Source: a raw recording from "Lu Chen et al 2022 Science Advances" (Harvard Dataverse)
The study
The authors imaged six awake, head-fixed mice with a miniscope and a behaviour camera while air, heat or von Frey filament stimuli were applied to the face, with whiskers full or removed. Other mice had fibre photometry. Their code scores stimuli, whisking and wiping.

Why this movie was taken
It is one of 36 miniscope sessions, six per mouse. Mouse c2h4 (C57, on a wheel, whiskers intact) received hand-held 0.4 g von Frey pokes, called noxious and lasting under 1 s, to the whisker pad every 20-30 s. Poke times were not deposited; the tool or a fingertip may enter the camera view. Synapsin-GCaMP6f reports calcium in layer 2/3 of barrel cortex, around the C2 barrel. Large left panel: smoothed local dF/F, background subtracted; black is each pixel's 30th percentile, white +8.0%. Vessel outlines there can come from motion or blood volume. Top right: raw fluorescence, half size. Bottom right: the mouse; whisk cycles are not resolved. The 160 frames, each 0.2 s (mean of four), cover 117-149 s of 20 min, an excerpt not chosen for content. Brain panels are rigidly motion-corrected; camera sync is approximate, so sub-second lags are unreliable. Pixel size unknown.

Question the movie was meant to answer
Does calcium in barrel cortex change around facial pokes or the mouse's movements, and where?

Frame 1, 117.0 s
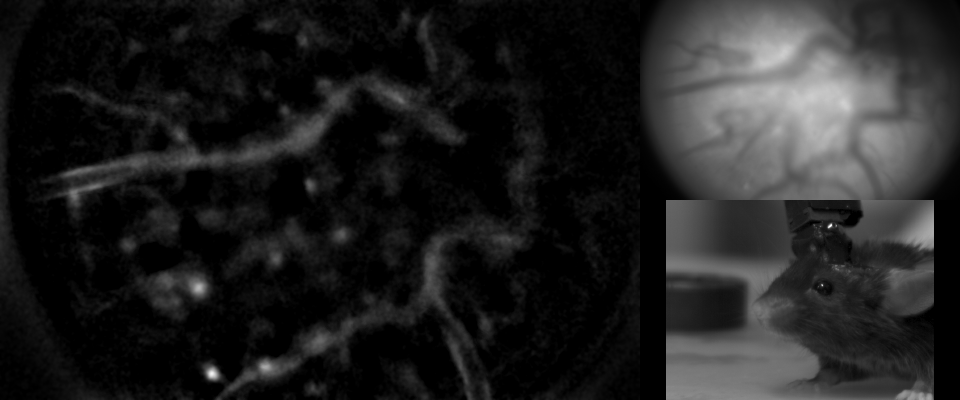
Layer 2/3 neurons of the barrel cortex receive touch signals that travel from whisker follicles and facial skin through the trigeminal ganglion, brainstem and thalamus, mostly by way of layer 4. Local and long-range inputs then shape their output, including those linked to whisking and arousal. In other work these neurons fire sparsely, so even a strong touch usually recruits only a minority. GCaMP6f brightens when spikes let calcium in, and decays over a few hundred milliseconds, so it reports recent firing with some blur. The synapsin promoter labels neurons broadly, without separating excitatory from inhibitory cells. A 0.4 g poke probably drives low-threshold touch afferents as well as nociceptors, so a response here would not by itself mean pain, and the facial or body movement it provokes could add its own signal.

At this moment the cortex looks sparsely active: a few compact spots, probably single somata or small groups, stand above baseline between and beside the large surface vessels, while most of the tissue is near its floor. The bright vessel outlines more likely reflect slight brain movement or blood volume than spiking. The mouse has its eye open and no filament or hand is in view, so this is probably activity between pokes.

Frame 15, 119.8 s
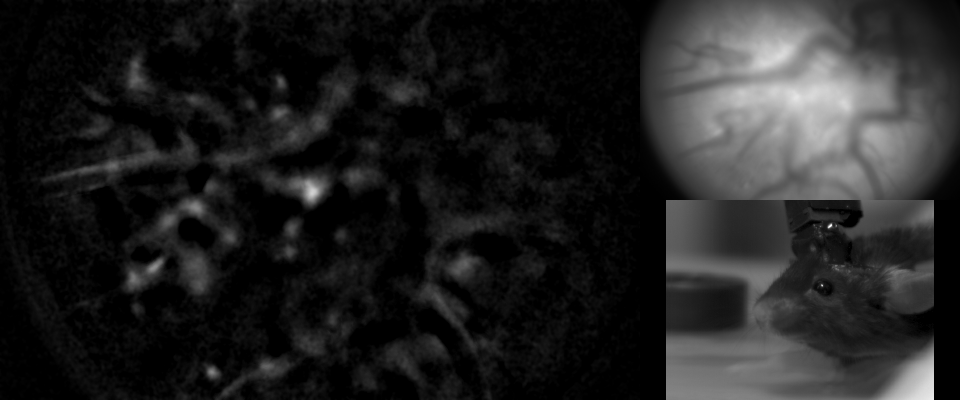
Activity in layer 2/3 moves to different places as the mouse starts to step, and fluorescence also lifts across the whole field. A compact source below the large vessel climbs from about 118.4 s and is still bright at 119.8 s. This is longer than a single GCaMP6f transient, so one cell or a small cluster is probably firing repeatedly. Meanwhile the spots that were brightest at first weaken, and fainter patches, including an arc, emerge nearby. Such turnover fits sparse firing shared among different neurons.

Raw fluorescence rises by about 8% across the field between 118.0 and 119.0 s, then holds; local subtraction hides this. Neuropil and many weakly active cells could contribute. In other work, about a third of barrel-cortex layer 2/3 neurons became more active at run onset, and running raised activity more than whisking alone [PMC6565743]. The rim brightens too, so scattered light or an optical change may add.

The forepaws blur from about 118.2 s and sweep forward by 119.4-119.8 s, and the body and ear change posture. No filament is seen touching the whisker pad; the pale object entering behind the mouse by 119.8 s is unidentified, so a poke response cannot be claimed.

The vessel outlines fade and break up with almost no sideways shift of the brain, which suggests a blood-volume change. The sharp, elongated flash present by 117.6 s beside a dark patch could still be an edge rather than a soma firing.

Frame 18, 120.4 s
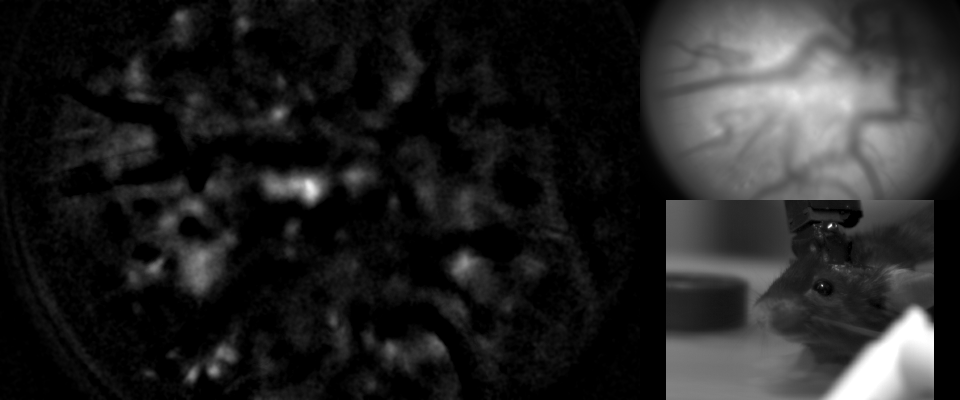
Several small groups of layer 2/3 neurons become more active together as the mouse keeps stepping, while much of the cortex stays near baseline. The central source already active at 119.8 s extends sideways into a short bar by 120.0 s and stays bright, so neighbouring cells have probably joined it. The patch beside the dark-centred arc and one across the field also strengthen, and a cluster of spots emerges near the field edge by 120.4 s. Scattered sites like these fit sparse recruitment better than a single column-wide response.

The pale object now looks like the experimenter's gloved hand, advancing with a thin line, probably the filament, that reaches toward the back of the whisker pad by 120.4 s. Skin contact is not resolved, and the central increase precedes this close approach. Stepping, whisker touch and arousal remain possible drivers.

The large vessels turn from bright to dark, and the upper one looks slightly wider against its surroundings, while the brain barely shifts sideways. More absorbing blood, probably from dilation about two seconds after stepping began, fits best. It makes signals along their borders less trustworthy.

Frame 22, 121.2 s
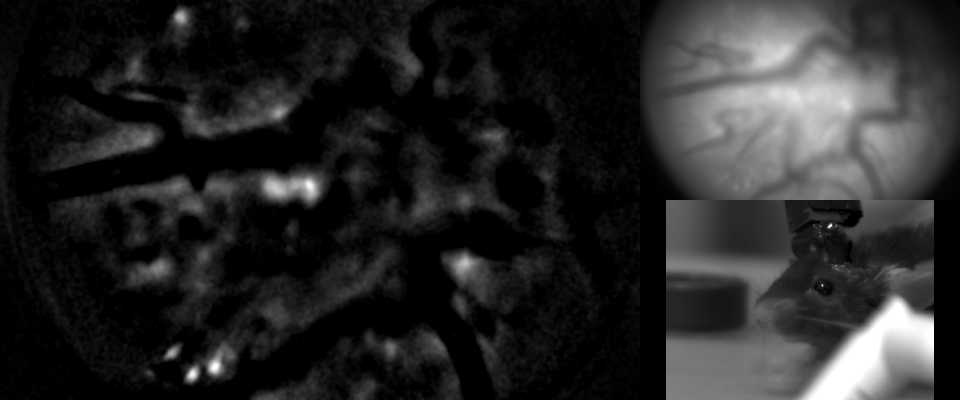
Layer 2/3 keeps the same few groups active as the filament nears the whisker pad of a mouse that is still stepping, with no new field-wide response. The central pair stays bright throughout, its two lobes becoming more equal, which fits continued firing in at least two neighbouring cells or clusters. The group near the field edge strengthens by 121.2 s and also stands out in raw fluorescence, so its calcium rise is probably real, while the patch beside the dark-centred arc fades.

The thin line, probably the filament, creeps forward until its tip overlies the back of the pad at 121.2 s. Droppings on the wheel pass under the mouse from 120.6 s, so it has not stopped for the approach. Skin indentation and a clear flinch are not visible, so contact is uncertain. Because the central activity was already present, it cannot be credited to a poke.

The large vessels darken steadily across their full width, and the upper one looks about 15% wider than at rest by 121.0 s. Widening and deepening together fit dilation better than sideways motion or defocus, although local background subtraction could exaggerate the bright tissue bordering them.

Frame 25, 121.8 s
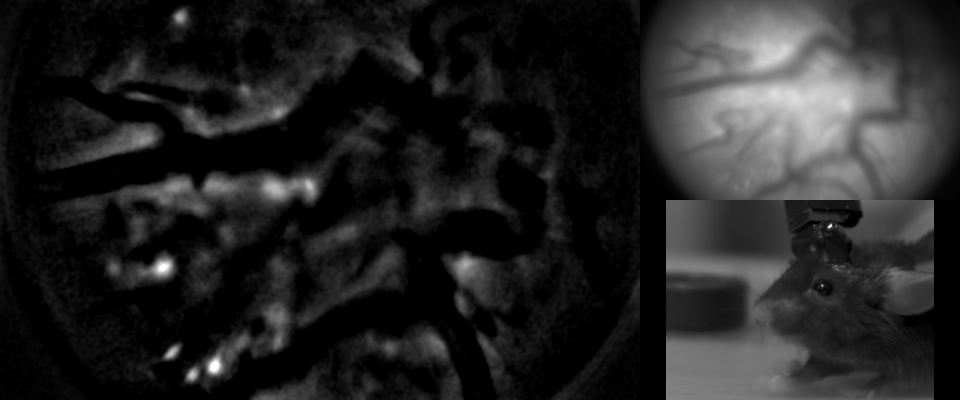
The cortex gives its largest and broadest calcium signal so far as the mouse makes a fast face and forepaw movement with the filament at the whisker pad. At 121.4 s raw fluorescence jumps by up to about 25% in a soft patch between the central group and the lower vessel, with a weaker rise over most of the field. More than half of the jump is gone by 121.6 s and nearly all by 121.8 s. A brief, synchronous burst in many cells and their neuropil, read through GCaMP6f, would look like this. Local subtraction leaves only a faint, broad brightening of it. The brain does not shift measurably, and motion would not favour one patch of tissue, although the brightened rim shows that scattered or optical light adds a few percent.

At that moment the snout and cheek blur, the eye narrows and the filament line dissolves into blurred, curved streaks. Paw-like blur lies below the snout through 121.6 s, and by 121.8 s the hand has gone and the face is sharp again. This is probably a poke with a withdrawal or brief wipe. Filament touch, paw and whisker contact and the movement itself could all drive the burst, and their order cannot be told at this frame rate.

Against this, the patch beside the dark-centred arc sharpens into a bright spot by 121.6 s and stays bright, so a few cells there may fire on. The central pair dims, probably as firing slows and calcium clears, and the edge cluster persists.

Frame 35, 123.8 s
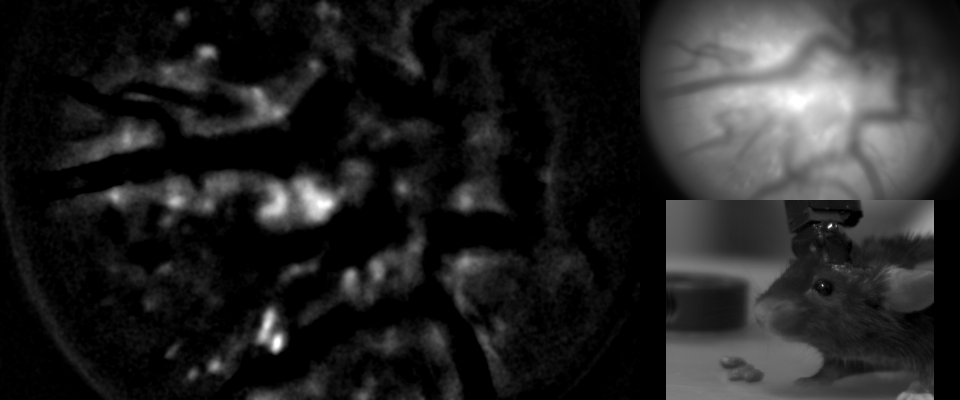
Layer 2/3 becomes more active after the probable poke, with groups rising in sequence and lasting for different times. Near the fork of the lower vessel, one spot flares by 122.2 s and has lost more than half of that by 122.8 s, as a brief burst would look through GCaMP6f. Its neighbour peaks around 122.8 s, then dims. The paired spots further along this vessel build from 122.2 s and stay bright, suggesting continued firing.

The central group recovers and swells, especially from 122.4 to 123.2 s, and holds to 123.8 s. The centre also brightens in raw fluorescence, so more cells and surrounding neuropil are probably active, and local subtraction may hide a wider rise. Meanwhile the patch beside the arc fades.

The central surge comes about a second after the brief, broad burst at 121.4 s. The mouse is walking again: droppings ride under it on the wheel until about 123.6 s, when the paw comes to rest, with no hand in view. Running, paw contact or arousal therefore fits better than a direct touch response, although delayed poke effects remain possible. The large vessels are at their widest around 121.8-122.6 s, so changes along their dark borders may be vascular.

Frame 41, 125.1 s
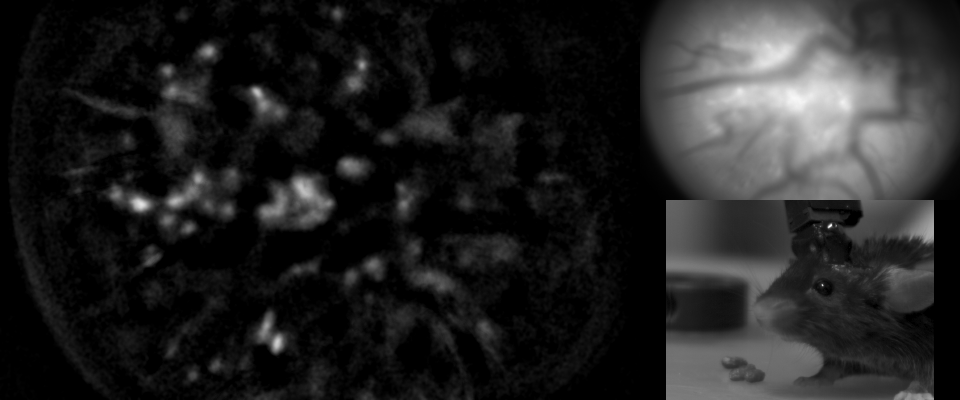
Layer 2/3 activity redistributes while the mouse sits almost still with no hand in view, so firing outlasts the fast facial movement by more than three seconds. The central group keeps its shape but dims gradually, and its brightest lobe loses its lead by 124.6 s. This is too slow for GCaMP6f clearing alone, so its cells are probably still firing at a falling rate. The paired spots by the lower vessel hold until about 124.8 s, then weaken. Meanwhile, the row beside the central group resolves into separate spots. Its outermost member brightens, especially by 125.1 s, and another small group emerges across the large vessel, suggesting that other neurons are joining in.

The large vessels' dark bands fade, and so do the continuous bright strips along them. This supports a blood-volume or focus change that is now reversing, and means the strips were probably not neural. It may also unmask nearby cells, so some apparent recruitment is uncertain. With little visible movement, lingering arousal, unresolved whisking or local recurrent activity could sustain the firing.

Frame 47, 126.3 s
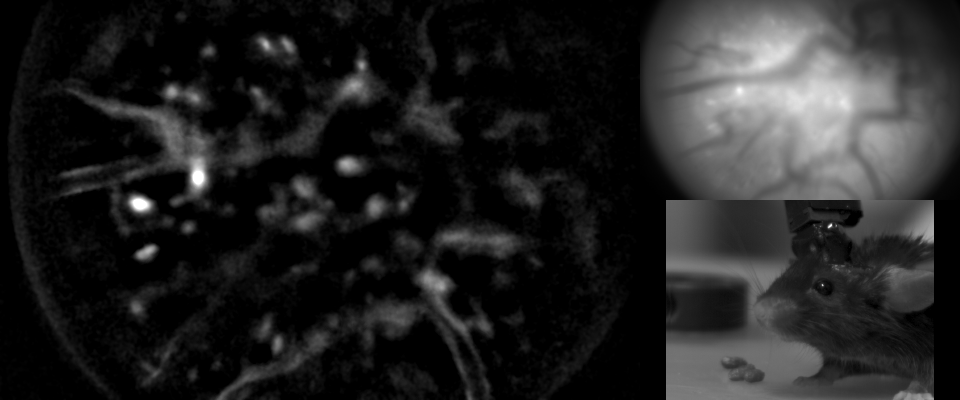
Layer 2/3 activity narrows to a few strong sources while the mouse stays nearly still, with no hand in view. In the row beside the central group, the outermost source nears its peak by about 125.5 s. The one against the large vessel climbs steadily from 125.3 to 125.9 s and then holds, and a third, on the far side of the row, sharpens. The source against the vessel also stands out in raw fluorescence, so local subtraction did not create it. Repeated firing in one or a few cells per site would explain the slow rise and plateau. Meanwhile the central group keeps dimming and breaks into fainter spots, and the lower-vessel pair fades, probably as firing there winds down.

The large vessels, dark earlier, now turn bright along their length. This smooth reversal fits falling blood volume or a focus shift, not spiking. A focus shift could also sharpen somata, so part of the apparent recruitment may be optical. Nothing visible triggers it: spontaneous firing or unresolved whisking is more likely than a new poke.

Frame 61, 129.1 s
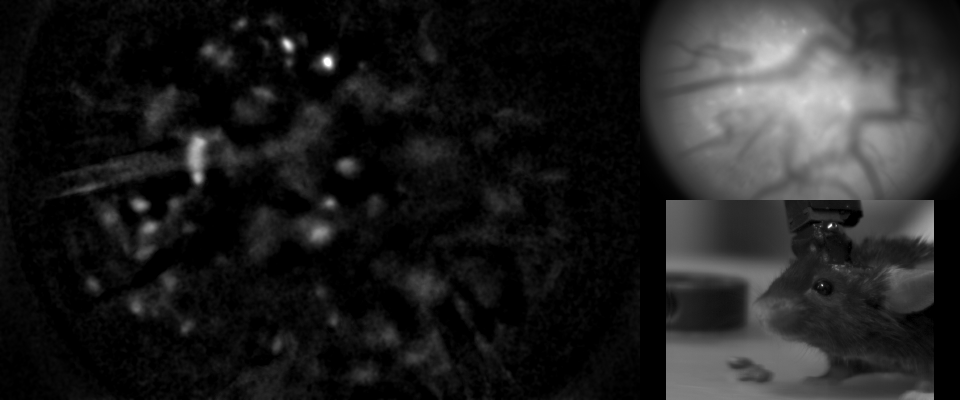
Layer 2/3 activity passes from the sources that dominated at 126.3 s to others, beginning before the mouse shifts its posture. The row's outermost source dims steadily from about 126.5 s, as if its firing were winding down. Across the large vessel, one cell of an existing pair flares by 127.3 s. A separate source beside it then builds from a faint spot to among the brightest by 129.1 s, so its cell or cells are probably firing repeatedly. Part of the central group also sharpens again, and weak spots emerge below the row by 128.1 s.

The source against the vessel loses its bright end while a bar crossing the vessel strengthens, then fades. My earlier reading of one or a few firing cells is therefore less secure here, since vascular or focus changes could shape the bar. Vessel outlines fade unevenly, briefly returning at 128.1 s.

The long whiskers change position between 126.9 and 127.7 s while the paw stays almost in place. The wheel and trunk then creep from about 128.1 s and shift more clearly at 128.9-129.1 s, with no hand in view. Whisker movement could thus accompany the first flare, and posture or arousal the later firing, but individual whisk cycles are not resolved.

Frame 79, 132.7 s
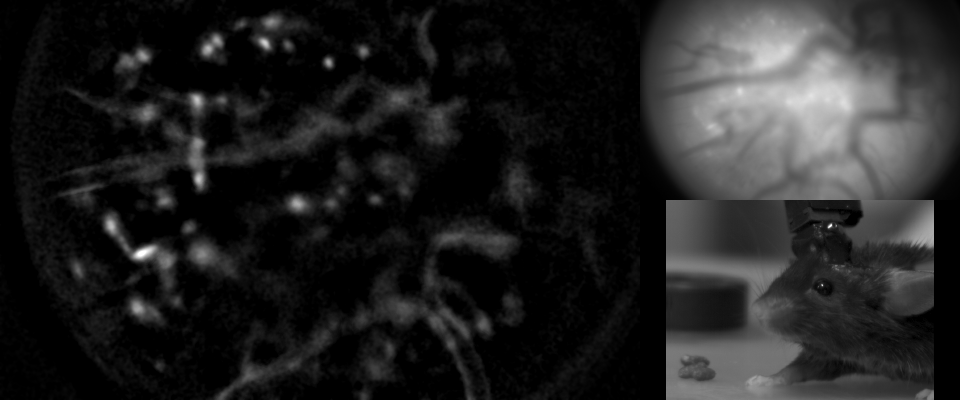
Layer 2/3 recruits a strong new focus as the mouse repositions its forelimb. Near small vessel branches, a weak source appears by 129.7 s, becomes one of the brightest by 130.9-131.5 s, then dims. It also brightens in raw fluorescence, so local subtraction did not invent it. Repeated firing in a small group would explain this rise and fall, although the narrow arm that joins it by 131.5 s may be a displaced vessel edge.

The forelimb and wheel surface blur at 130.3 s, and the paw then rests forward, with no hand in view. The focus starts slightly earlier but grows mainly around this movement, so motor signals, paw touch or arousal fit better than a poke. Meanwhile, the strongest source across the large vessel fades and neighbouring cells brighten by 132.1 s.

The bar crossing that vessel lengthens into a thin, beaded line, making displacement or a vascular origin likelier than somatic firing. The vessels broadly brighten by 132.7 s, another probable blood-volume or focus change.

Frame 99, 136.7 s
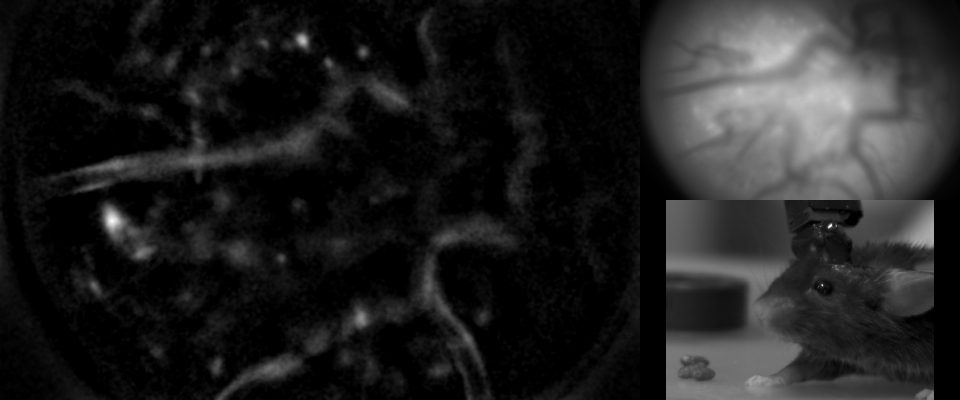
Layer 2/3 settles into quieter, sparser firing while the mouse holds still with its paw planted and no hand in view. Most groups that were active at 132.7 s dim over the next few seconds, including the cells across the large vessel, as expected if firing falls once the limb movement is over.

Two local events break this decline. A broad, soft-edged source builds from 134.1 s, peaks near 135.3 s and mostly fades by 136.1 s. Its blur suggests out-of-focus cells or neuropil rather than one sharp soma. Then, between 136.1 and 136.7 s, the far end of the narrow arm flares abruptly, as a burst in one or a few cells would. My displaced-edge reading therefore looks less likely for that end of the arm. With no visible trigger, spontaneous firing or unresolved whisking is probable.

The large vessels stay bright and peak near 135.3 s, while the bar crossing one fades steadily, so the bar is not simply following that vessel's brightness. Its origin remains uncertain.

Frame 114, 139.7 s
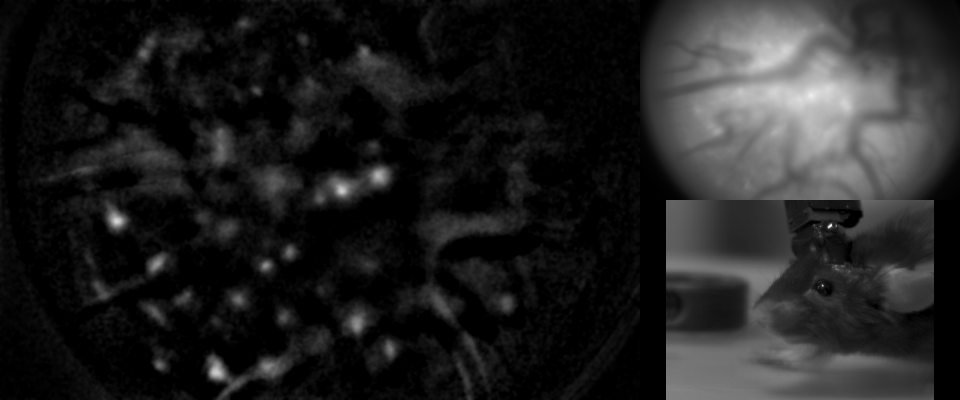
Layer 2/3 recruits many scattered neurons around the mouse's change from rest to stepping, roughly doubling the number of compact bright sources. Between the two large vessels, compact sources emerge from 137.1 s, multiply by 137.7 s and are strong by 138.3 s, while the paw still looks planted. They rise at different times: an elongated source peaks near 138.3 s, whereas a pair of spots stays bright until about 139.1 s. Separate cells or small clusters are therefore probably firing, rather than one column switching on together.

The wheel and trunk nudge slightly at about 137.7 s, then the forelimb sweeps from 138.5 s and blurs again at 139.7 s as the object on the wheel leaves view, so the mouse is stepping. No hand appears. The first sources precede even the small nudge, but the strongest recruitment does not. Motor preparation, arousal or unresolved whisking fits the start better than paw touch alone, and body movement may add later. Raw fluorescence also lifts by about 4% across the field around step onset, so neuropil or an optical change is probably involved.

By 139.7 s many of these cells dim while a central row brightens. Vessel outlines abruptly break up then, with dark strips beside them, so vascular or optical changes may add to the late, soft patches nearby.

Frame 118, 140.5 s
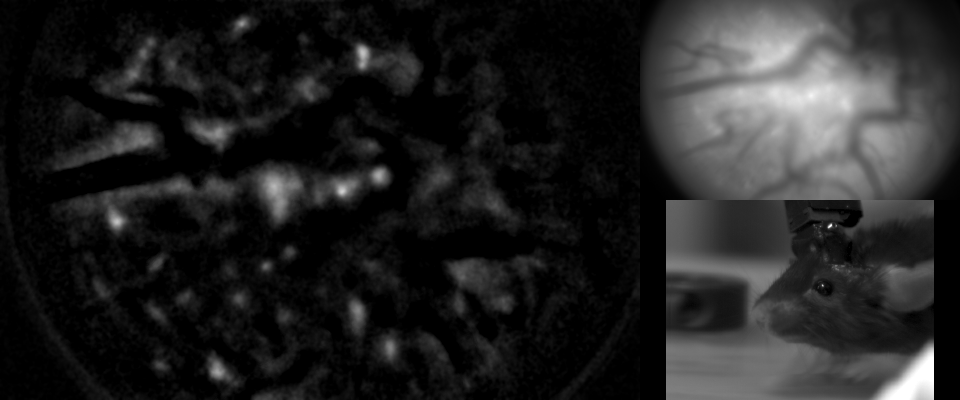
Layer 2/3 activity contracts from the scattered recruitment toward the central group as the mouse keeps stepping. Many compact sources between the large vessels dim gradually, including the close pair of spots, as expected if their firing has slowed. The central row stays bright, easing slightly by 140.5 s, while a soft, tapering patch beside it grows steadily from 139.9 s. Out-of-focus cells and neuropil are probably active there, although the darkening vessel next to it may exaggerate the rise. A compact source near the far bend of that vessel also brightens.

The large vessels darken progressively across their width, so the dark strips at 139.7 s were probably the start of this change. The upper vessel also looks wider, by about 17% at 140.4 s compared with 138.7 s. This begins about a second after stepping did, as locomotion-linked dilation would; in other work locomotion strongly dilates arteries in somatosensory cortex [PMC7556878]. The bright strips alongside are probably not firing.

The forepaws blur repeatedly. A pale object, probably the gloved hand, enters from 140.1-140.3 s but is far from the whisker pad, so these changes precede any visible poke.

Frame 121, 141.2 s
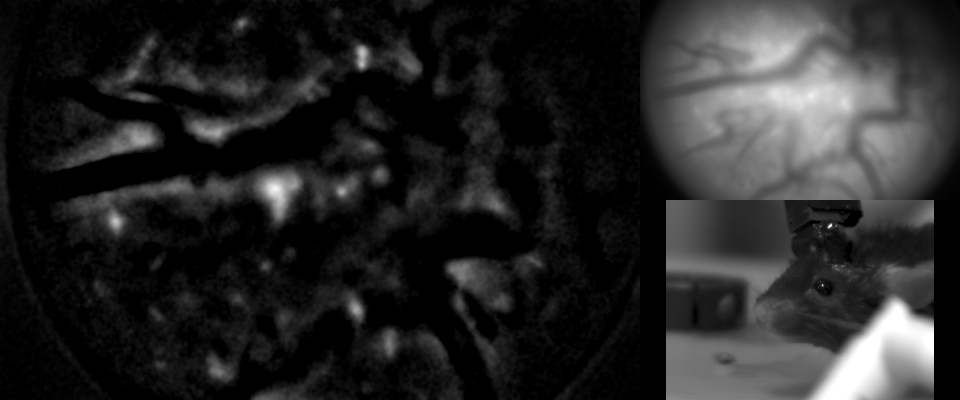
Layer 2/3 activity keeps narrowing to the central group as the filament nears the face, with no new recruitment that could be called a poke response. The soft, tapering patch brightens and gains a more compact core by 140.9-141.2 s, so its cells are probably still firing. The two compact spots beside it dim, as do many remaining sources between the large vessels, which fits slowing activity and calcium clearance.

The large vessels darken further, and the dark change spreads along the lower vessel's branch by 140.9 s. The upper vessel keeps widening as it darkens, which favours dilation and more blood absorption after stepping began over a focus shift, since defocus would wash out its contrast. It may also dim nearby cells and exaggerate the bright tissue alongside.

The wheel surface, blurred at first, is sharp by 141.2 s, so the wheel has slowed, at least for that moment. The hand advances quickly, and a thin line, probably the filament, now reaches toward the back of the whisker pad. The face stays sharp without a visible flinch, so contact is unproven.

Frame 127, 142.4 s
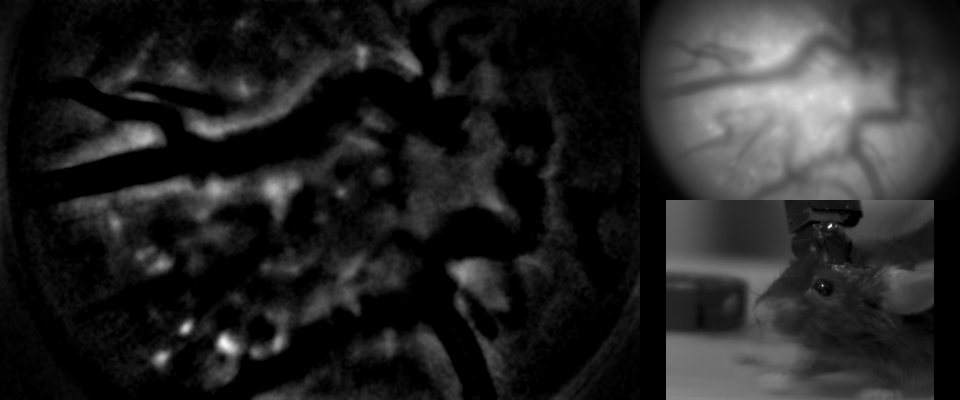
Layer 2/3 recruits a new local group around a probable poke, while the central group winds down. Near the lower vessel, toward the field edge, a faint ring and neighbouring spots appear by 141.6-141.8 s, then strengthen into several compact bright sources by 142.4 s. Small spots also emerge there in raw fluorescence, supporting real calcium rises in several cells. Another pair nearby brightens from 142.0 s. The central patch dims over about half a second, as slowing spikes and calcium clearance would produce.

A broad rise accompanies this. Raw fluorescence lifts by about 5% in the tissue between the large vessels by 141.8 s and by about 3% over the field, and the field-wide part is gone by 142.2 s. Many weakly active cells and neuropil could produce it, but it is far smaller than the burst at 121.4 s.

The filament still overlies the pad at 141.8 s. At 142.0 s the cheek and lower face blur and the line is replaced by a curved one, as if the filament were bending against the skin, and the hand sweeps away by 142.4 s. The forelimb and wheel already move from 141.6 s, however, so touch, stepping, whisking and arousal cannot be separated, nor can a sub-second order be trusted. The vessels stay dark with little further change, so a simple vascular shift poorly explains the new spots, though slight displacement may shape the dark-centred rings.

